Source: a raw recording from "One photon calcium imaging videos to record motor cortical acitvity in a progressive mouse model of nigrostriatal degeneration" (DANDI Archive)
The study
The authors imaged primary motor cortex (M1) repeatedly at several ages in MitoPark mice, which gradually lose nigrostriatal dopamine neurons, and in controls, during a reach-to-grasp task.

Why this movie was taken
It is one of many recordings in this longitudinal collection, not chosen for its content, so it may be uneventful. Control mouse ncb1898, 20-week age point, freely moving; reach times are not given. AAV-delivered CaMKII-GCaMP6f (brighter as calcium rises when a neuron fires) labels excitatory neurons, listed as layer 5 intratelencephalic (IT) cells. A head-mounted one-photon microscope views M1 from the side through a prism GRIN lens. Left: fluorescence with out-of-focus glow, fixed contrast; any blood vessels look dark. Right: same field, local dF/F minus its 25 px blur (removes field-wide changes), zeroed at each pixel's 25th percentile, -0.2% (black) to +3.0% (white); active neurons appear as bright spots, but vessel edges can show with motion or width changes. Excerpt 0-59.45 s (raw frames 5227-6423 of 24527, 20 Hz), 7 frames averaged into each, about 0.35 s, so fast events are blurred. No motion or bleaching correction. Scale not recorded; orientation may be rotated or mirrored.

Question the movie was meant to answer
Which M1 sites change in calcium signal, when and how often, in a control mouse during a reach-to-grasp session?

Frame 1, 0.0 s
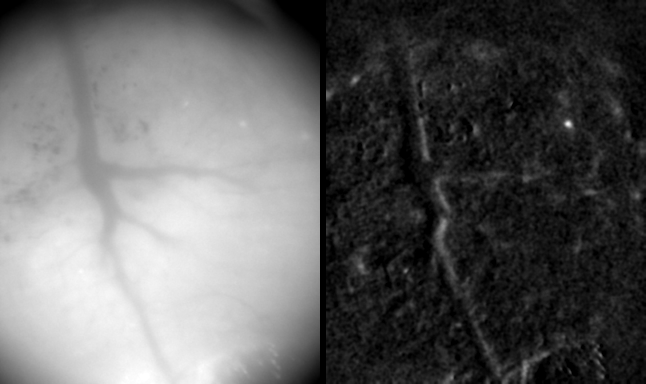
This is the motor cortex of a control mouse with its dopamine supply intact, seen from the side through a prism. Excitatory neurons, listed as layer 5 intratelencephalic cells, carry GCaMP6f. These cells link cortical areas and project to striatum in both hemispheres, where dopamine shapes how cortical input is used. When such a neuron fires, calcium enters through voltage-gated channels and GCaMP6f brightens within tens to hundreds of milliseconds, then fades over roughly a second, so each spot reports a recent burst rather than single spikes. The recording asks which cells fire, when and how often around reaching, though nothing here marks a reach.

At this moment activity is sparse. One compact, soma-sized site beyond the end of the upper vessel branch stands well above its baseline and also shows faintly in the raw fluorescence, so it is probably a single neuron firing. Weaker, broader patches near the field edge could be out-of-focus cells or neuropil. The branching vessel is dark because haemoglobin absorbs light and blood carries no indicator. Its trunk is bright along one flank and dark along the other, which fits a small sideways shift of the tissue better than dilation or neural activity.

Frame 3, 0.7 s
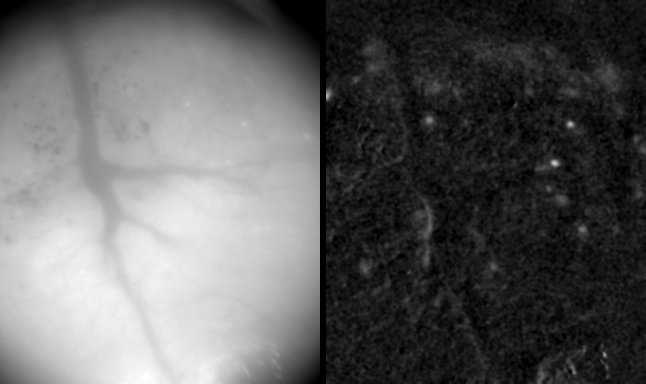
Several more neurons have become active within under a second, while the first stays above baseline, only slightly dimmer. A new compact site at the far end of the upper vessel branch was absent at 0.3 s and is now among the brightest. It also shows in the raw fluorescence, so a burst in one cell is more likely than a vessel-edge effect. Another site, beside the upper trunk, was faint at 0.3 s and has strengthened, as expected if calcium was still accumulating during continued firing. A weaker site below the lower side branch switched on by 0.3 s and is holding.

These staggered onsets suggest individual cells joining a loosely timed group, perhaps through shared input, though one episode cannot show that. The trunk's strong edge signal vanished by 0.3 s and only a weaker curved segment has returned, supporting brief tissue movement; these round sites do not share its pattern.

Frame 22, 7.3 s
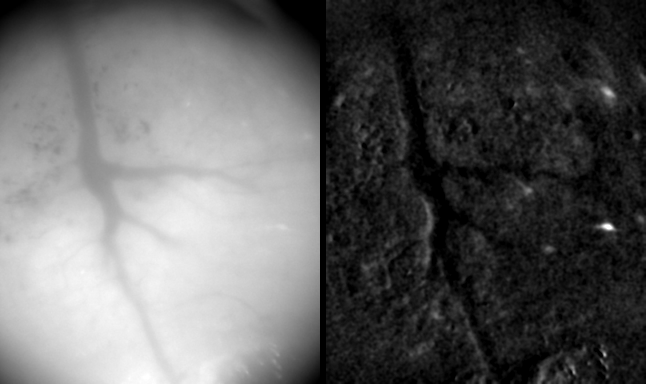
The network changes hands over these seconds: the first group of neurons falls quiet and different ones take over. The cell at the far end of the upper vessel branch fades by 1.7 s and is near baseline by 2.8 s, as expected after a short burst. The first active neuron instead recovers from a small dip, is strongest around 3.1 s (about 2.5% dF/F) and fades mainly after 4.9 s. The far-end cell's signal halved in about a second, so this one probably kept firing or burst repeatedly. A neuron farther out below the upper branch fires twice: a brief burst at 5.9 s ebbs by 6.6 s, and a stronger one makes it the brightest cell at 7.3 s. Its elongated signal also shows in the raw fluorescence. It may be a soma with part of a dendrite, but astigmatism in GRIN lenses grows steeply toward the field edge (PMC10838304) and could stretch a round soma.

Between 6.3 and 7.3 s the whole vessel tree turns dark relative to the surrounding tissue. The vessels lose light while nearby tissue does not brighten, so a broad neuropil calcium rise fits poorly. The tissue shifts sideways at the same time, making a linked focus change likely, though vessel dilation could contribute.

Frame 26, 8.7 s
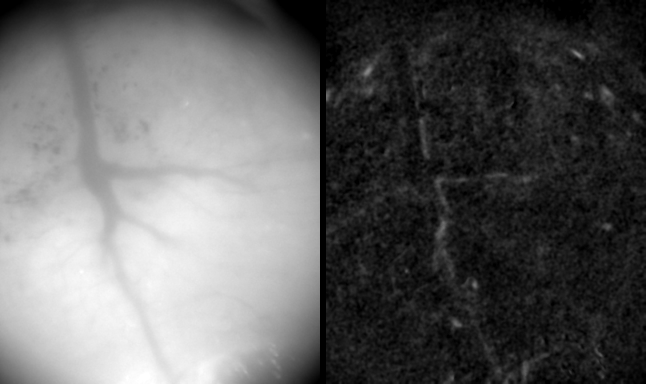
The active group changes again: two neurons wind down as others start. The elongated neuron below the upper branch dims steadily from 7.3 to 8.7 s, as expected when firing stops and calcium is cleared. The cell near the far edge peaks at 7.7 s, just after it, then fades at much the same rate, so the two bursts were offset rather than different in length. A neuron across the trunk, near the field margin, is weakly raised at 7.3 s, peaks at 8.0 s and is weaker by 8.7 s, while another near the opposite upper margin emerges at 8.0 s and is still bright. Two small sites beside the lower trunk appear by 8.4 s, but they could be edge effects.

The vessel tree loses its dark contrast between 8.0 and 8.7 s, and the bright rim swaps flanks in the last step, as the tissue shifts back past its usual position. The dark contrast ends with the displacement, so movement or refocusing probably produced much of it; a change in vessel width is not excluded.

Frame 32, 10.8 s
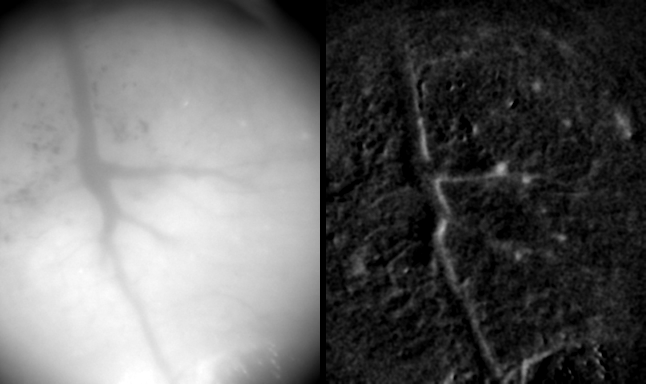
Firing passes from neurons near the field margins to a new, staggered set of sites closer to the vessel branches. Across the trunk, a broad site emerges at 9.1 s, peaks near 9.4 s and fades slowly, while a cell beyond the upper branch brightens at 9.4 s and is gone by 10.1 s. Several sites near the lower side branch become active from 9.8 s. The strongest, beside the upper branch, appears only at 10.8 s; its rounded shape suggests a soma, though the adjoining vessel edge may add to it. These separate onsets fit individual bursts better than one synchronous volley, but shared input remains possible.

Tissue movement also increases: one trunk flank brightens and the other darkens at 9.8 s, weakens at 10.1 s, then returns, and small dark specks show the same relief. That points to displacement, perhaps from the animal moving, rather than dilation. The two sites beside the lower trunk faded as this edge strengthened, so I was probably too ready to call them edge effects.

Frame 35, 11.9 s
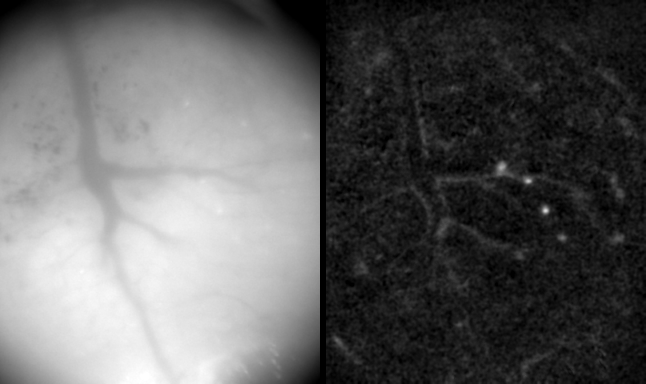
A small cluster of neurons around the upper vessel branch reaches its peak together and begins to wind down. The cell beside the branch is brightest around 11.2 s, and its neighbour farther along the branch climbs from faint to intense by 11.2 s and holds through 11.5 s. A third cell, between the upper and lower branches, is barely detectable at 10.8 s and peaks near 11.5 s. The last two also show in the raw fluorescence. All three have dimmed by 11.9 s, as expected if firing slackens and calcium is cleared. Overlapping activity in neighbouring cells suggests shared input, but onset differences of a few tenths of a second are too close to the frame averaging to show spread from cell to cell.

The relief along the trunk and specks collapses by 11.2 s while these cells stay bright, so the site beside the branch is more securely neuronal. By 11.9 s both trunk flanks are weakly bright, which fits slight refocusing or narrowing better than sideways shift.

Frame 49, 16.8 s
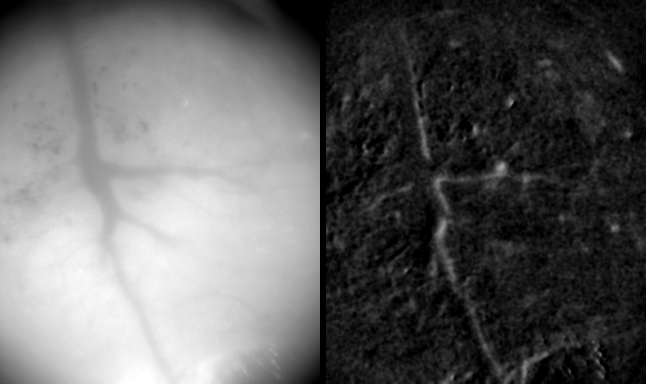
Neurons in the cluster around the upper vessel branch fire again, but now separately. The cell farther along the branch has ebbed to a weak signal by 12.6 s, reaches its strongest so far by 13.6 s, then fades over the next two to three seconds. The cell beside the branch, only weakly raised meanwhile, strengthens at 15.0 s, doubles within one frame to a plateau from 15.4 to 16.1 s, and has dimmed by 16.8 s. A cell across the trunk fires briefly with it, peaking at 15.4 s. An elongated neuron farther out below the branch is active at 12.6 s, near baseline at 13.6 s and active again by 14.3-15.0 s. These gaps and returns fit repeated bursts with calcium clearance between them. My inference of shared input from the earlier overlap now looks weaker: common drive could still recruit these cells, but it does not keep them in step.

Relief along the trunk and specks rises at 13.6-14.3 s, eases, and is strongest at 16.8 s, pointing to renewed tissue movement. A new bright-and-dark spot above the branch overlies a steadily fluorescent point, so displacement explains its two-toned look and probably most of its signal.

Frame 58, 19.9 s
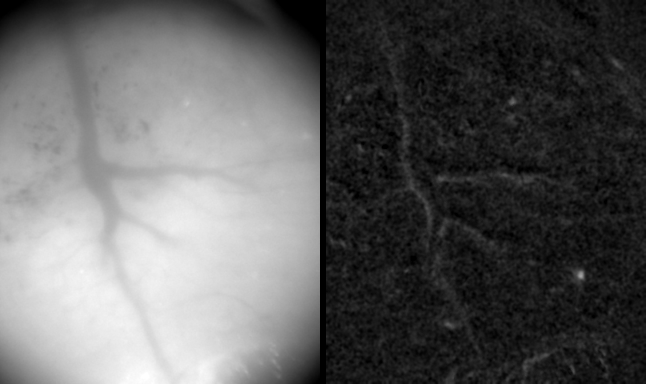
The neuron beside the upper vessel branch finishes its burst and falls to near baseline by about 18.2 s, while a compact site farther along, probably the same neighbour seen earlier, fires intensely. That neighbour is barely raised at 16.8 s, strongest by 17.5 s and visible in the raw fluorescence, then dims steadily to a faint trace by 18.9 s. A fast rise with a one-second decay fits a short burst followed by calcium clearance. The two cells again fire out of step, which supports separate bursts over tightly shared drive.

Activity is then sparse. An elongated site across the lower trunk appears briefly at 18.9 s, and by 19.9 s a previously silent neuron far below the side branches is the strongest in the field, with a weaker site near the lower trunk.

Vessel and speck relief returns at 18.2 s, then swaps flanks between 19.6 and 19.9 s. This points to tissue shifting back and forth; the neighbour's smooth decay does not follow it.

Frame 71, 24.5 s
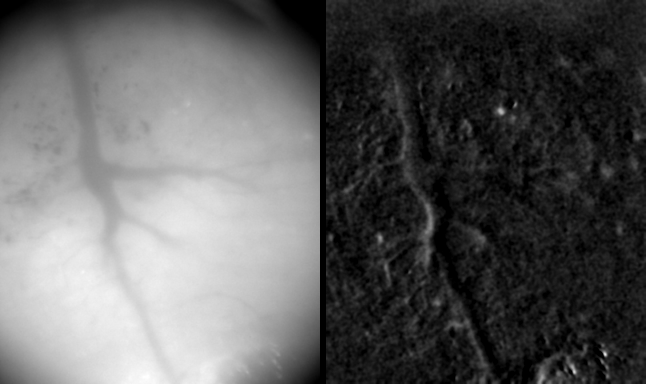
Layer 5 firing thins to a lull, then resumes in different neurons. The cell far below the side branches drops from the strongest signal to half its peak by 20.6 s and to near baseline by 21.0 s, as expected after a brief burst. The neuron above the end of the upper branch, the first one active in this movie, fires again: it appears at 20.6 s, peaks near 21.3 s and is fading at 22.4 s, when few sites are active. A cell above the middle of that branch then emerges at 23.1 s, is intense by 23.8 s and stays bright at 24.5 s, suggesting continued firing. Another, across the lower trunk, begins in the same lull but climbs more slowly and is holding at 24.5 s. Common input could have recruited both, though one overlap is weak evidence.

Strong relief along the trunk and specks at 24.5 s points to renewed tissue displacement. The cell above the branch brightened before it, supporting real activity, whereas the bright-and-dark spot beside it again overlies a steadily fluorescent point. The thin streak below the cell across the trunk could be a dendrite or a small vessel's edge.

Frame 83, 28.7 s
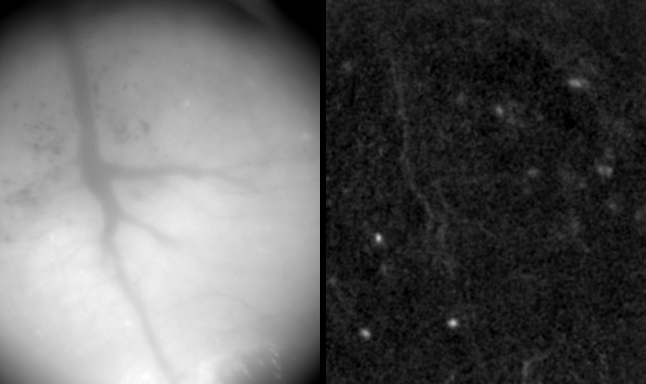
Layer 5 activity moves toward the lower trunk, where a few neurons stay active for seconds while others fire only briefly. The cell beside the trunk grows from a weak streak into a compact, intense site by 25.9-26.6 s, also visible in the raw fluorescence, holds to 28.0 s and has lost about a third of its signal by 28.7 s. The neuron across the trunk keeps building, levels off by about 26.6 s and is still high at 28.7 s. Such plateaus outlast a single GCaMP6f transient, so continued or repeated firing is likely. An elongated cell far beyond the side branches, by contrast, peaks near 26.6 s and is well down by 28.0 s, fitting one short burst.

Relief along the trunk and specks persists through 28.0 s, then collapses by 28.7 s, suggesting the tissue stayed displaced, perhaps during a held posture, then returned. The cell above the upper branch stays weakly raised after its bright-and-dark neighbour disappears, confirming their separation. The streak across the trunk also largely vanishes, favouring a displaced edge over a dendrite.

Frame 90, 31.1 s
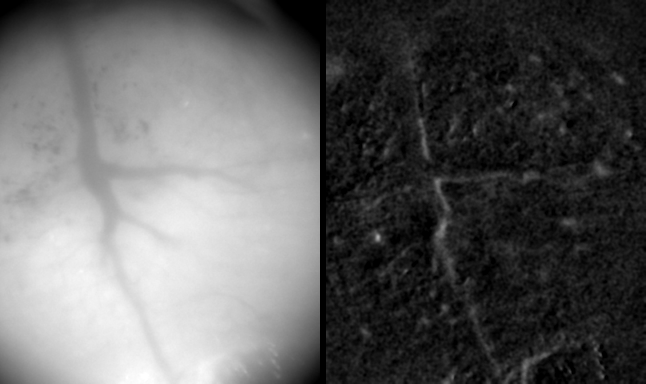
The layer 5 neurons that had stayed active near the lower trunk now wind down at different times. The cell beside the trunk declines smoothly, from 1.7% dF/F at 28.7 s to half that by 30.1 s, as expected when firing stops and calcium is cleared. Of the two neurons across the trunk, the one farther down holds to about 29.4 s and then declines gradually. The upper one stays bright through 30.8 s and dims only at 31.1 s, so it probably kept firing for longer. Different endings suggest that these cells were not held active by one tightly shared drive.

New activity is weak: an elongated site by the lower side branch appears by 29.7 s and fades by 30.8 s, and a faint pair above the upper branch is briefly joined by a thin bridge, perhaps neurites.

Relief lights one trunk flank at 29.4 s, subsides, then returns at 31.1 s on the opposite flank and along the upper branch. The tissue probably moved in a different direction, so the brightening site on that branch may be partly an edge effect.

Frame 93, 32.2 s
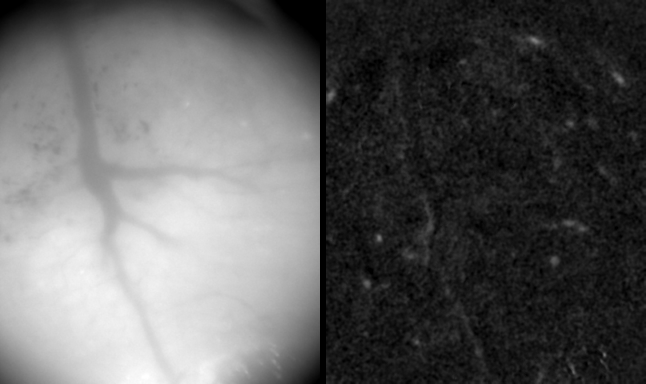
Several layer 5 neurons start firing as the tissue settles, mostly beyond the vessel branches and near the field margins. An elongated site beyond the lower side branch peaks at 31.5 s and then ebbs slowly, while the cell just outside it joins by 32.2 s, so the pair looks like one longer signal. A compact neighbour below emerges at 31.5 s and is clearer by 31.8 s. An elongated site near the upper margin appears at 31.8 s and brightens slightly. By 32.2 s a weak pair has appeared above the end of the upper branch, one of them the cell that opened the movie, and a further cell, previously silent, is active across the lower trunk. These onsets, spread over about a second, fit loosely shared drive at most.

The upper neuron across the trunk dims only slightly, so its activity is ending slowly or being topped up by more firing. Trunk and branch relief nearly vanishes by 31.8 s, probably as the tissue returns toward its earlier position. The site on the upper branch disappears with it, favouring an edge effect. The weak rim on the trunk's opposite flank at 32.2 s suggests slight residual movement.

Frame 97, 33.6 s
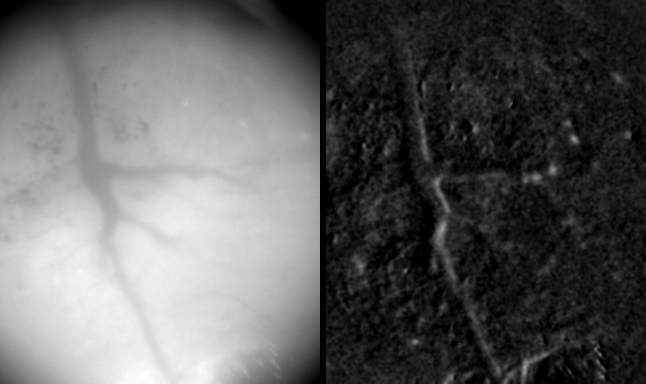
The layer 5 neurons outlying the vessel branches finish short bursts while activity passes between close neighbours beyond the upper branch. Across the trunk, a cell lying between the two that had been active for seconds flares at 32.5 s, visibly in the raw fluorescence too, and has largely faded by 33.2 s. It had been silent, so this is a short burst in a third cell. The long-active upper one fades steadily, and the lower one is already quiet. Beyond the lower side branch, the elongated site fades first; its compact neighbour peaks around 32.5-32.9 s, then dims.

In the pair above the end of the upper branch, one cell peaks around 32.5-32.9 s and the adjacent one by 33.2-33.6 s. Both are visible together, so this is not one cell displaced. Staggered shared input is possible, but one sequence cannot show it.

Relief along the trunk appears at 33.2 s and spreads to the specks by 33.6 s, so the tissue is moving again. Spots along the upper branch rise with it, leaving edge effects and firing hard to separate.

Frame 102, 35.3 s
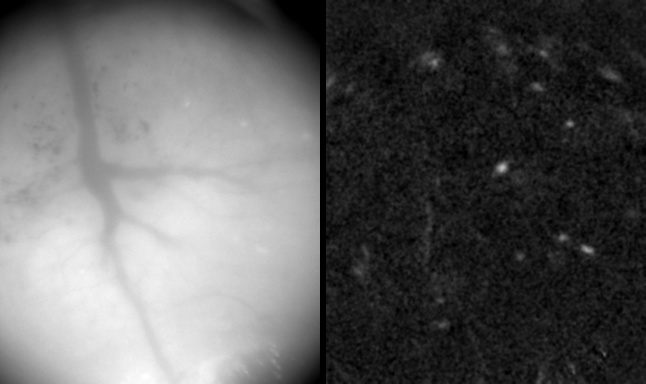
Layer 5 activity hands over again, building from a few scattered neurons to one of the broader groups so far. Above the end of the upper branch, one cell of the earlier pair sharpens by 34.3 s, also in the raw fluorescence, and stays active while its neighbour fades. That reverses their last handover and fits renewed firing. A broad site beside the upper trunk emerges at 34.3 s, is strong through 34.6-35.0 s and lingers; it may be an out-of-focus soma or several neurites.

By 35.3 s the cell beside the middle of the upper branch, quiet since about 19 s, has become the strongest again. Two neurons beyond the lower side branch, faint at 35.0 s, intensify; the elongated one is the cell that burst near 12.6, 14.7 and 26.6 s. Shared drive, perhaps movement-related, could recruit them.

Relief ebbs, surges at 35.0 s and almost vanishes at 35.3 s, so tissue displacement cannot explain the new cells. Of the earlier spots along the upper branch, the clearest stays faint in the surge, although the sideways shift is as large as when it was bright, which favours firing there.

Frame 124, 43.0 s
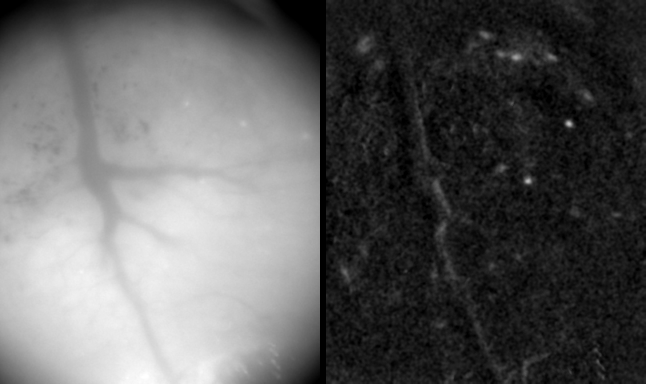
The broad group of layer 5 neurons disperses, activity thins, and a new group forms near the upper margin. The cell near the middle of the upper branch peaks at 36.0 s, has halved by 36.7 s and lingers, with a small fresh rise at 39.9 s, so it probably fired again. Both neurons beyond the lower side branch have faded by 36.7-37.1 s, but another there fires a short burst at 37.1 s. The compact cell above the end of the upper branch weakens at 36.0-37.1 s, recovers by 37.8 s and is bright at most later looks, strongest near 42.3 s and obvious in the raw fluorescence, suggesting repeated or sustained firing.

An elongated cell near the upper margin appears by 40.6 s; by 43.0 s several neighbours are active. So is a compact cell just below the upper branch, at the position of the neighbour that burst at 11.5, 13.6 and 17.5 s. Local shared input is possible.

Trunk relief swaps flanks and peaks at 39.2 s, nearly vanishes at 41.6 s, then returns, so the tissue shifts repeatedly. The new sites were absent at that peak, favouring firing. The mid-branch cell's second rise comes as the relief subsides, so it is not simply an edge effect.

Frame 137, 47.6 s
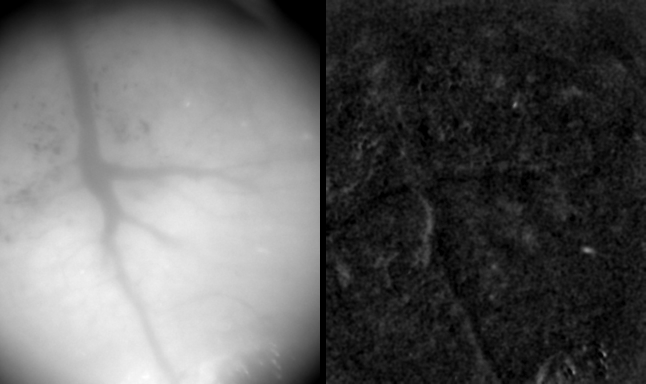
The layer 5 group near the upper margin falls silent, and activity passes through a few neurons along the upper branch. The brightest margin cell peaks at 43.4-43.7 s and dims steadily, and the group is nearly gone by 45.5 s, a roughly shared ending that leaves common drive possible. Just below the branch, one cell peaks at 43.4 s and has lost most of its signal by 44.4 s. Its close neighbour on the branch, weak until then, flares at 45.5 s and decays by 46.9 s. These are separate short bursts, and the branch shows no rim at the flare. The compact cell above the branch's end finally goes quiet. By 47.2 s one neuron beyond the lower side branch stands out, also in the raw fluorescence.

The steadily fluorescent point above the branch brightens from about 43 s, is round and strongest at 45.1-46.2 s while trunk relief is weak, and then fades, so it is probably a neuron that fires too. Relief peaks at 44.4 s, returns at 46.9 s and swaps flanks by 47.6 s, so tissue movement continues.

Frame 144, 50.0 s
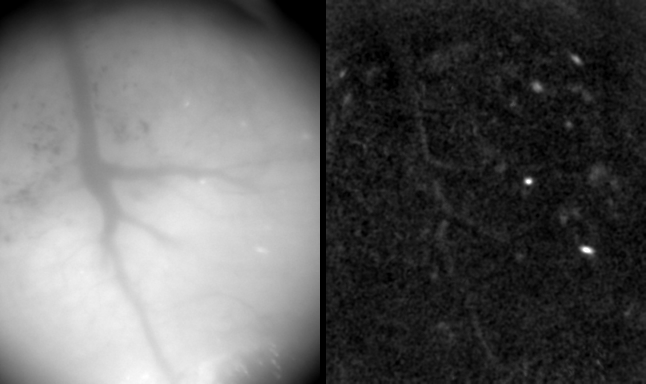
Layer 5 firing drops to a brief lull, then rebuilds into a broader group that joins in steps over about a second. The neuron beyond the lower side branch fades by 48.3 s, reappears by 49.0 s, and by 50.0 s is intense and obvious in the raw fluorescence, so it probably burst again. A nearby cell and the compact one above the end of the upper branch also appear by 49.0 s, then weaken. Cells near the upper margin follow from 49.3 s. Just below the upper branch, a soma-sized site goes from faint at 49.7 s to among the brightest at 50.0 s, as a strong new burst would. Shared drive could recruit these cells, but their different time courses argue against one volley.

Tissue displacement is strongest at 47.9-48.3 s and reverses at 49.0 and 49.3 s. The group builds afterwards, so movement-related input is possible. The steadily fluorescent point above the branch follows the relief here, favouring displacement over firing this time.

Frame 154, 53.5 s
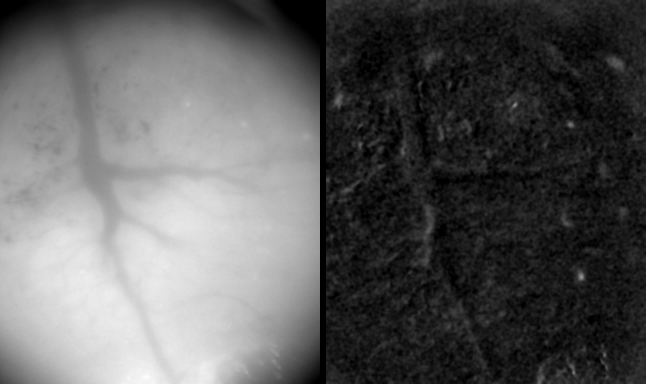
The broader layer 5 group keeps taking in new cells until about 52 s, then collapses into another lull. The neuron beyond the lower side branch dims steadily from 50.0 s, while the one just below the upper branch stays intense through 50.7 s and then fades to a trace by 52.5 s, as expected when firing stops and calcium is cleared. Others join late: sites near the field margin across the trunk, the compact cell above the end of the branch, which strengthens again, and the cell on the branch itself, which peaks at 51.4-51.8 s and is mostly gone by 52.5 s. Around 51.4-52.1 s about nine or ten sites are active at once, though the first to fire are already fading. These offset peaks fit loose recruitment rather than one volley. At 52.8 s few neurons remain active, and by 53.2-53.5 s the cell far below the side branches, last seen firing at 19.9 s, bursts again.

Trunk relief peaks at 51.1 s, before the on-branch site, so displacement alone is unlikely to explain it. Relief vanishes at 52.8 s, then returns along the upper branch with a bright and a dark flank, suggesting movement in another direction. The steadily fluorescent point again shows displacement, perhaps over modest activity.

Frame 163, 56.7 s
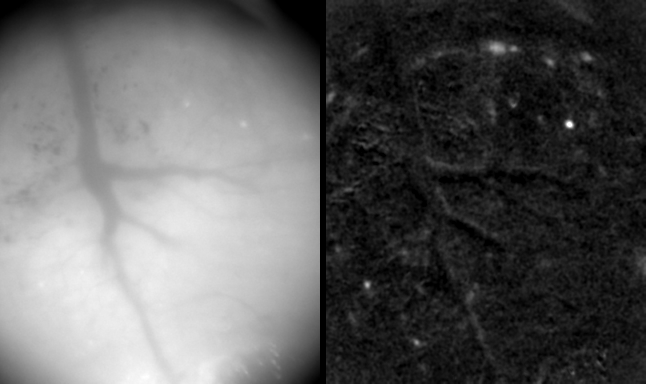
The layer 5 population leaves its lull and recruits a broad group within about 0.7 s. The cell beyond the side branches has faded by 54.6 s, when few neurons are active. By 54.9-55.3 s several upper-margin sites and the compact cell above the end of the upper branch have brightened together. That cell, only weakly raised before, stays intense through 56.7 s and is obvious in the raw fluorescence, so sustained or repeated firing is likely. The margin sites then diverge: the one nearest the trunk fades to a thin arc while a central one strengthens. Across the lower trunk, compact cells become clear only by 56.0-56.7 s; the brightest, which peaks at 56.3 s, is the one that flared at 32.5 s. A shared drive may start the group, with each cell following its own course.

Sideways displacement peaks at 55.6 s, after the group has begun, and then leaves the trunk. A smaller shift along the trunk persists through 56.7 s and keeps the upper branch in relief. The compact cell stays bright throughout, favouring firing there. Movement-related input could have recruited the group, but no reach is recorded. The vessels darken at 55.3-55.6 s while nearby tissue dims slightly rather than brightening, so displacement or refocusing fits better than rising neuropil calcium.

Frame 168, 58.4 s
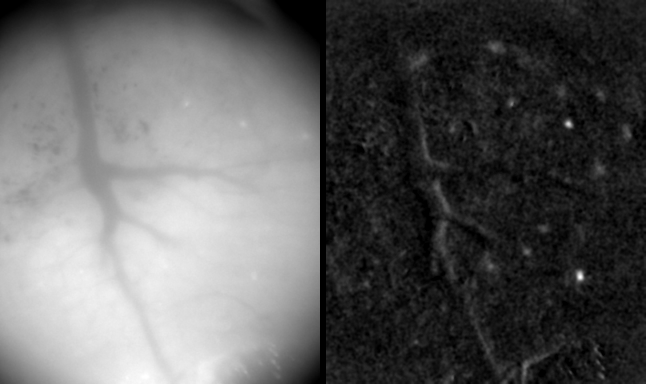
The broad layer 5 group disperses neuron by neuron, and firing moves toward the lower side branch. The central upper-margin site peaks near 57.0 s and fades steadily to a weak signal. Across the lower trunk, the cell that burst at 56.3 s fires a second, slightly stronger burst at 57.4 s and has faded to about a third by 58.1 s. The compact cell above the end of the upper branch peaks at 57.0 s and declines gradually from 57.7 s, after nearly three seconds at a high level, so its firing was probably sustained or repeated. The neuron far below the side branches, which burst at 19.9 and about 53.4 s, is weak at 57.7 s, bright by 58.1 s and strongest at 58.4 s, also in the raw fluorescence. Different endings again suggest that any shared drive set the start more than the duration.

Relief shifts abruptly to the trunk and lower side branch at 58.4 s, probably as the tissue moves in a new direction. The burst below the side branches began before that, favouring firing. The steadily fluorescent point stays bright throughout, so modest firing cannot be excluded.

